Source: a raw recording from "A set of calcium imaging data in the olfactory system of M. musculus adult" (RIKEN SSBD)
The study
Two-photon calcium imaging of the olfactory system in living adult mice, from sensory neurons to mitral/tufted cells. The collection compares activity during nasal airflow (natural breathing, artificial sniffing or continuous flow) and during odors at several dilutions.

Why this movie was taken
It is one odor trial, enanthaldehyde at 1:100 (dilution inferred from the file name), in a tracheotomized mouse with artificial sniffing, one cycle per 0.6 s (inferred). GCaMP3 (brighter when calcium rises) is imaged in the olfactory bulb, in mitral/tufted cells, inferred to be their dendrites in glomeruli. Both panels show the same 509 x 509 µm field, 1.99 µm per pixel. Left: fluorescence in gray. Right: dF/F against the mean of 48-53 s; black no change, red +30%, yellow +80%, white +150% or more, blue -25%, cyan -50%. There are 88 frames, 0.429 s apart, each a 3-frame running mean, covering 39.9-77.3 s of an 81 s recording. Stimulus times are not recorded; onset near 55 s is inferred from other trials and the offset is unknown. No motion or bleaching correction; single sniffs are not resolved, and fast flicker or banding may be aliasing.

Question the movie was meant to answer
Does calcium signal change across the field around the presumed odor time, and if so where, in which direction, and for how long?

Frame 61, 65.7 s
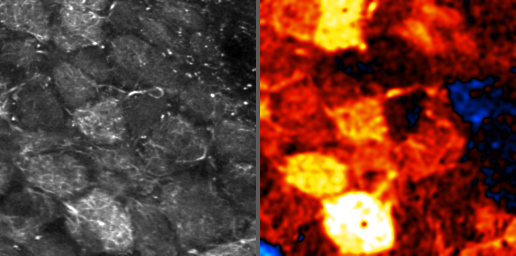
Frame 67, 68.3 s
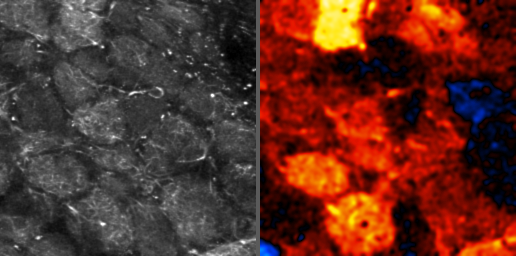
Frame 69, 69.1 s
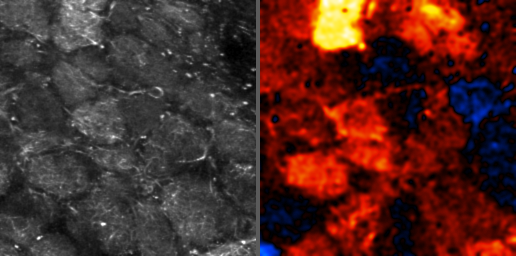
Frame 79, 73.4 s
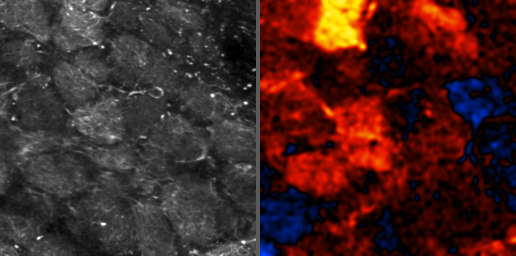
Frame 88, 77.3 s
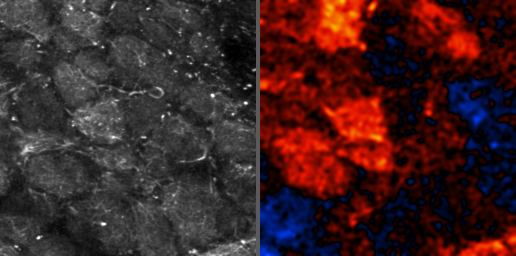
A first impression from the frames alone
A silenced fibrous tuft refills about 20 s after the response began. Seen: the tuft passes +150% early, loses most of its signal by about 63 s, sits slightly below reference along its border with the oval glomerulus near 73 s, then refills from about +8% to +28% by 77.3 s. Its fibres brighten again in raw fluorescence while the neighbours are flat or falling. The notes report nearly the same delay in a second trial. A reproducible reactivation about 10 s after the presumed odor end is not explained by odor, sniff rhythm or GCaMP3 decay. Inference: slow rebound after inhibition or adaptation, recovery of airflow drive, or a feedback circuit with a long delay.

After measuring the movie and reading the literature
Two early-fading glomeruli brighten again after odor
In a mouse smell center, 2 of 15 measured patches, both of which responded strongly to an odor and then faded early, grew brighter again about 8 seconds after the odor apparently stopped, in both of the two trials examined; the cause is untested.

What decides the cause could not be tested: there is no blank trial, odor trace, airflow trace or sensory-terminal movie. What follows is a repeatable observation with an inferred mechanism.

Enanthaldehyde ignites much of this olfactory bulb field at about 55 s. 'Big' and 'oval' stay bright until they drop together at 67.4-67.8 s, one frame earlier in trial 8, as does the odor onset, so this probably marks odor end (inference). The fibrous tuft and a triangular glomerulus above it reach the display ceiling but lose half their signal by about 60 s, while odor is apparently still on.

The refill is real. In 2 of 15 units, in 2 of 2 trials, late signal rises beyond every baseline window; the other 13 do not. The tuft climbs from +6% near 73 s to +38% at 77.2 s in trial 9 and from +11% to +36% in trial 8. It holds the largest late gains among 380 tiles in both, and the trials' late-change maps correlate at 0.84. Drift is at most 0.3 px and no frames repeat. The running mean cannot make such a rise, and GCaMP3 decay cannot. Two bright reference spots did vary, one upward in trial 9, so a small focus effect is not wholly excluded.

The first account needs changing: the tuft mean never goes below reference, it is not the only unit, and the delay is about 8 s after presumed odor end. The movie stops while the rise continues.

Both refilling units faded early, and two other units step up at presumed offset, so post-odor excitation is staggered. My leading reading is recovery of blocked or desensitized sensory input while residual odorant persists, at 35%. Measurements against it: 5 of 7 early-fading units do not refill, topR among them, and the refill in trial 8 does not show the 0.45 s lead seen at onset, which leans towards an unrecorded airflow or valve event at fixed clock time (25%). That timing test is weak, since its fit is unconstrained. Release from inhibition (20%) gains little from the tuft-versus-top correlation, because frame-by-frame changes are almost uncorrelated.

The record reports no such result; the likely source paper could not be opened. The nearest paper opened, PMC13066794, shows long inverted afterimages in the same kind of glomeruli. What is left as new is narrow: two faded ON glomeruli that re-brighten about 8 s after presumed odor end. Blank trials, varied odor duration, a photoionization trace and longer recording would decide.

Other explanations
1. Hardware event near 75 s (airflow, valve, vacuum or odor line), about 25%. For: rise falls at nearly the same clock time in both trials and does not show the 0.45 s lead of the odor onset; no stimulus trace exists; flow and pressure drive some glomeruli (PMC6768483). Against: only 2 of 15 units rise. Needs a blank trial, not available.
2. Release from inhibition or a slow network OFF response, about 20%. For: tuft rises as 'top' falls (r = -0.97, -0.86 at 74-77 s); OFF responses exist in M/T glomeruli. Against: frame-to-frame changes of tuft and top over 68-77 s are nearly uncorrelated (-0.17, -0.22; triangular 0.11, 0.00), and other units also give strong raw correlations in trial 9, so the raw r is uninformative; over 70-74.5 s its sign differs between trials.
3. Late feedback or spontaneous burst, about 12%. Spontaneous patches occur elsewhere before odor; coincidence in two units and two trials argues against.
4. Focus shift, motion, bleed-through or display artefact, about 3%: checks. GCaMP3 decay cannot rise. The 3-frame running mean blurs timing by about 0.4 s but cannot create a rise over six or more frames; the excerpt ends at 77.3 of 81 s, so the rise is cut off before its peak or fate is known.
Remaining 5%: other.

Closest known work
Nearest: PMC13066794 (passages opened): mouse M/T glomerular GCaMP6f, 5 s odors; OFF responses anticorrelated with ON, lasting seconds to a minute. Same: M/T glomeruli, post-odor activity, rebound discussed. Differs: there ON-responding glomeruli tend to be suppressed afterwards. Left as new here: two ON glomeruli that fade and re-brighten about 8 s after presumed offset, not found in the passages read.
PMC3578271 (passages opened): OFF responses in 3% of juxtaglomerular cells and 2% of glomerular regions; locked to offset, shown with varied duration; no delayed second rise in passages read.
PMC4219419 (passages opened): occasional mitral OFF responses, none in almost 1000 tufted pairs.
PMC6768483 (passages opened): a few lateral-bulb sensory glomeruli respond post odor at 0.1% but not 1%; flow and pressure changes drive some glomeruli.
PMC4585128 (passages opened): sensory adaptation explains M/T glomerular habituation lasting minutes.
PMC8059884 (passages opened): diverse slow glutamate drive to M/T. PMC6397952 (passages opened): M/T cells signalling concentration decrements within a sniff.
PMC11908152 and PMC5719977: term search only, no match. Patterson et al. 2013 odor afterimage: cited in PMC13066794, not opened.

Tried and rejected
Sub-baseline silencing of the tuft: rejected. Uniqueness of the tuft: rejected. 'Every early-fading glomerulus refills': rejected, 2 of 7. Reciprocal inhibition from 'top': late correlation strong, frame-difference correlation near zero. Odor-locked versus clock-locked refill: attempted, fit unconstrained, values lean against an odor-locked lead. Motion, duplicated frames and display origin: not supported. A check returned nothing because the search limit was reached.

